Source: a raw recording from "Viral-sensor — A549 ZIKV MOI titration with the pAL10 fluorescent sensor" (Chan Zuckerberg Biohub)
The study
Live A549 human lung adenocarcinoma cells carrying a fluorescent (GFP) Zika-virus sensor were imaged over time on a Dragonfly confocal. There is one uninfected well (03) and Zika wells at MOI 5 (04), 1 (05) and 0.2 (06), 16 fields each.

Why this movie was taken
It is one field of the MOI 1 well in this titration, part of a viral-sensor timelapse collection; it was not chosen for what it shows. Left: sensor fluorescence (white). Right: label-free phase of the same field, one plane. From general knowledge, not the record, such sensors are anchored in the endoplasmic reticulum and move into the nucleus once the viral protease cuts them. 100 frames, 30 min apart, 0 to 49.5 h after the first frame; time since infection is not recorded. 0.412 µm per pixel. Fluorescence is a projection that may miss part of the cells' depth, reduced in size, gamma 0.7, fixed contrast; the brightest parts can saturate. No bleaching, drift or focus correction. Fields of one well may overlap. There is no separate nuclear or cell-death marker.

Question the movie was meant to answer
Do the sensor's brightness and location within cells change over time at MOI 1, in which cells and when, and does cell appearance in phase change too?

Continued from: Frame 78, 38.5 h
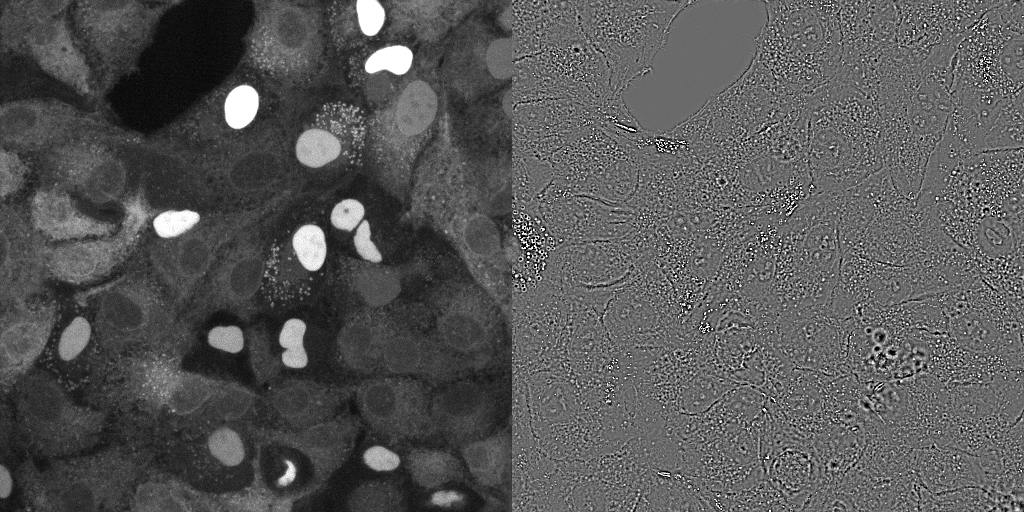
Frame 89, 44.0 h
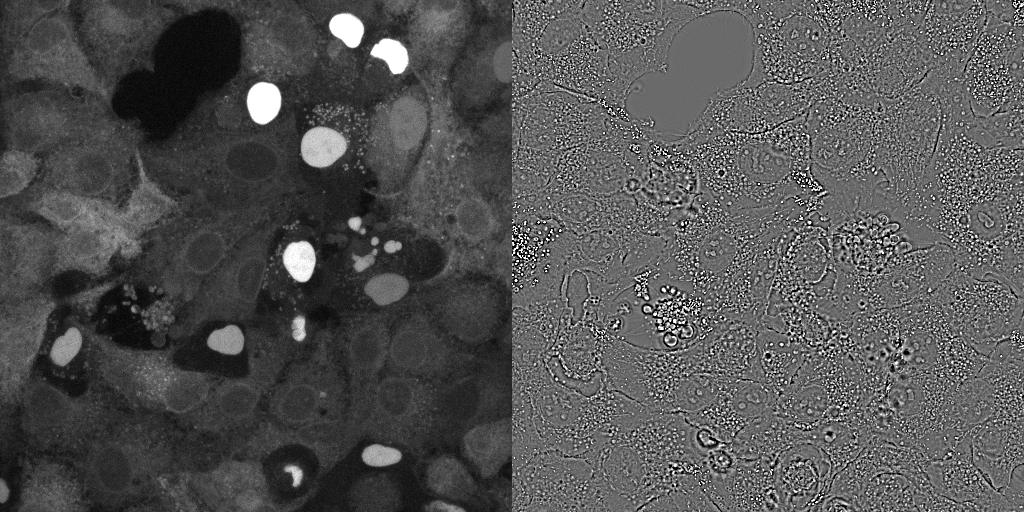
The infected sheet now enters a phase of overt cell death, with several cells collapsing within about 3 h. The weakly switched bottom cell contracts by 41.0 h and loses its nuclear GFP by 41.5 h. The left switcher's nucleus stays bright until 41.5 h, but by 42.0 h it is small and dim amid diffuse cytoplasmic signal and blebs, and then vanishes, probably through nuclear leakage followed by membrane failure.

The first switcher dies differently: both its nuclei are still intact at 43.5 h but fragmented into bright globules by 44.0 h, within one vesiculated, contracted phase body. This resembles apoptosis, with fragments still holding GFP, and their joint death favours a binucleate cell. The lobed central nucleus drops out of the imaged plane at 43.5 h as its cell rounds into a vesiculated body, and is much smaller when it reappears at 44.0 h.

Death follows release by roughly 7 to 31 h, so the switch does not set a fixed clock. A lower-left cell with a dark, rimmed nucleus contracts at 43.0 h and blebs apart by 43.5 h, so death does not require detectable release; bystander stress or undetected infection could explain it. Other switched cells, including both central daughters, remain intact.

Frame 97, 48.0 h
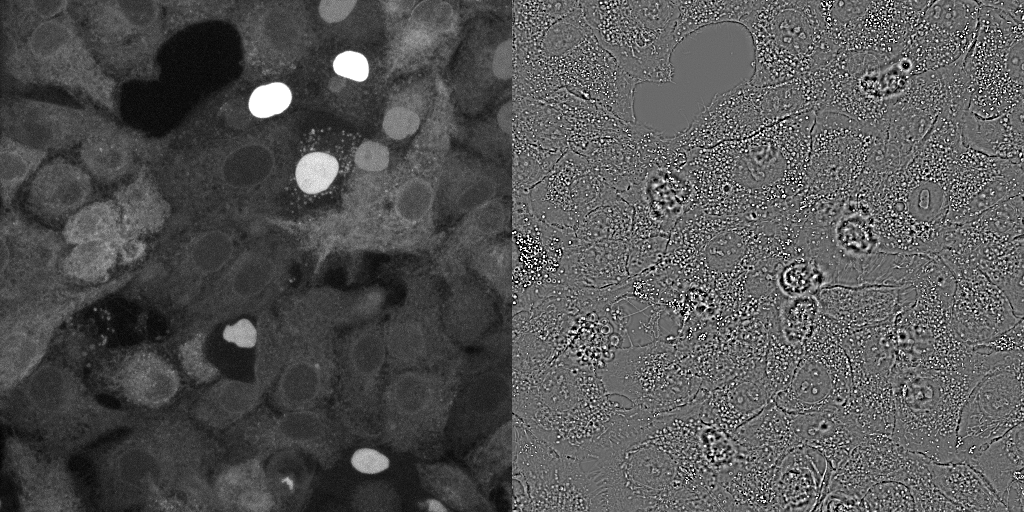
Sensor-switched cells keep dying while others still divide. The lower central daughter has an intact, bright nucleus at 44.0 h and has lost it by 44.5 h, as has the shrunken lobed nucleus nearby. Contracted, vesiculated phase bodies remain there beside briefly bare substrate, so membrane rupture with GFP escape is more likely than simple detachment. In the top-right pair, the nucleus bent around a round body disappears by 45.5 h and such a phase body appears, while its partner survives. The lower-left switched cell is slower: its nucleus is irregular at 46.5 h and gone by 47.0 h. At 48.0 h another nucleus right of centre has faded to a smear, too recently to call.

Meanwhile, the cell beside the surviving upper daughter loses its nuclear boundary by 44.5 h, with GFP around a dark centre, and by 46.0 h two daughters have refilled, round nuclei. This cell descends from the nucleus that was already bright at 0 h. Over the preceding 30 h its nuclear GFP has slightly declined and its ER signal has persisted, so its nuclear pool is probably protease-independent rather than a viral switch. A puncta-rich, unswitched lower-left cell also rounds around a dark bar at 46.5 h, probably metaphase. An unswitched neighbour spreads a broad, ER-rich lamella toward the space left by the dead cells, probably helping keep the sheet closed.

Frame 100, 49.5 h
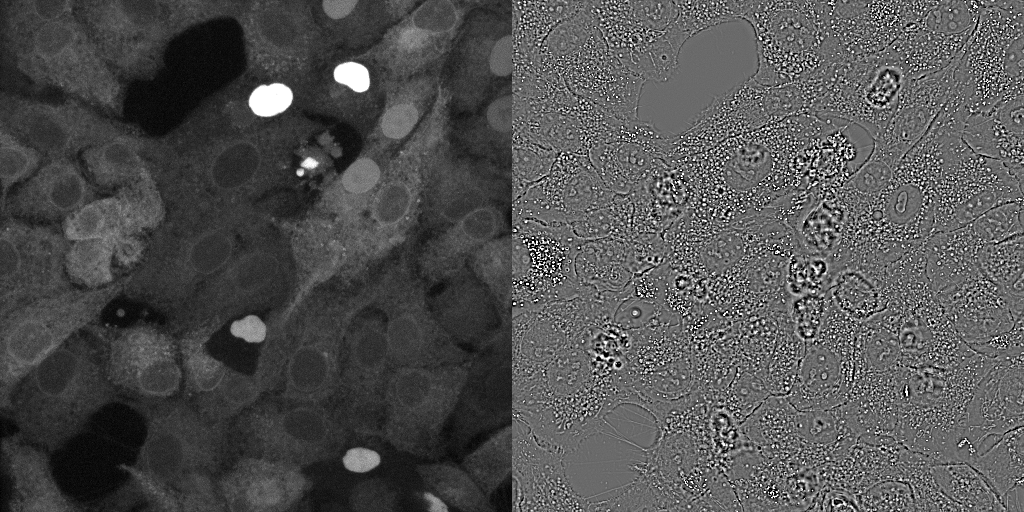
Sensor-switched cells keep dying as the movie ends, and one of them shows the order of collapse. The upper central daughter, strongly switched and punctate, holds its GFP in the nucleus at 48.0 h. By 48.5 h the nucleus has dimmed while the still-spread cytoplasm fills with diffuse GFP, so nuclear containment fails before the cell contracts or its plasma membrane fully leaks. By 49.0 h it has contracted and broken into bright globules within a vesiculated phase body. This resembles the first switcher's apoptosis-like end, although no death marker confirms the mechanism. Both central daughters have now died, about 16 h after their own switches.

The smear right of centre has disappeared, and an oval granular body lies nearby, making death there likely.

Cells at the lower left pull apart from 48.5 h, exposing substrate crossed by thin strands, so retraction now outpaces gap closure locally. The broad ER-rich cell instead elongates past the dead cells. Many neighbours keep rimmed, darker nuclei, so detectable sensor release remains incomplete across the population.

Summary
The GFP sensor reports where it is held: tethered, it marks the ER and nuclear rim; if NS2B-NS3 cuts the tether, freed GFP can enter the nucleus. At 0 h, almost all cells look uncleaved in a spreading, dividing sheet, apart from two bright nuclei at the field edge. One of these can be followed: it never brightens, keeps its ER signal and divides at 13 and 44.5 h, so it is probably not a viral switch. The first in-view switches come at 11.5-13.5 h in two cells, one without preceding mitosis. More follow at 13.5-21 h, several as sister pairs, then the two bright central daughters at 27-29 h and 32-34 h and a lower-left cell from about 29 h, consistent with staggered infection. Nuclear GFP builds up over hours as reticular ER signal fades, often leaving puncta, and several nuclei deform. Some switched cells still divide. One switched cell probably dies at 22.5-26 h, but most deaths cluster at 41-49.5 h, when cells lose or fragment their nuclear GFP and contract into vesiculated bodies. Unswitched neighbours keep spreading, and many remain rimmed at the end.

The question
The movie answers this partly. Sensor location clearly changes in a minority of cells: 11.5-13.5 h shows the first switches, 13.5-21 h a cluster, and 27-34 h later ones. Brightness rises in their nuclei and falls in their ER; modest dimming elsewhere could be bleaching, spreading or focus. Phase changes too, but usually much later: switched cells stay flat for hours, then vesiculated bodies appear mainly at 41-49.5 h. One unswitched cell also blebs apart. Three uninfected fields of the same experiment show no comparable filling of nuclei in sampled frames across 49.5 h, whereas an MOI 5 field shows filled nuclei by about 11.5 h and in most cells by 21 h, so the switch depends on infection. Without viral staining or a protease inhibitor, cleavage by NS2B-NS3 remains an inference, and no death marker shows how the cells die. Unknown infection time and a single MOI 1 field prevent timing from infection or separating initial infection from spread.

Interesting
1. Strongly switched cells still enter mitosis. The first switcher's GFP disperses at 21 h and refills two nuclei by 22.5 h; these stay together and fragment together at 44 h. The free-edge cell's neighbour repeats this at 33.5-35 h. Division is well supported; failed cytokinesis in the first is only probable. Membrane and tubulin markers, compared with uninfected cells, would test whether infection impairs abscission.

2. Switched nuclei become lobed or crescent-shaped around dim round bodies, and one crescent persists for many hours. Deformation is clear; indentation by viral replication compartments is a guess, although such compartments form beside the nucleus (PMC13517270) and cluster on one side of it in A549 cells (PMC13288479). Staining for NS3 or dsRNA with a lamin marker, or correlative electron microscopy, would identify the bodies.

3. In one dying cell, GFP leaves the nucleus at 48.5 h while the cytoplasm is still spread, before contraction at 49.0 h; the left switcher passes through a similar diffuse state at 42 h. Nuclear containment may fail early in death; I am moderately sure, from two cells at 30 min sampling. Faster imaging with caspase and membrane-permeability dyes, with and without caspase inhibition, would test the order and mechanism.

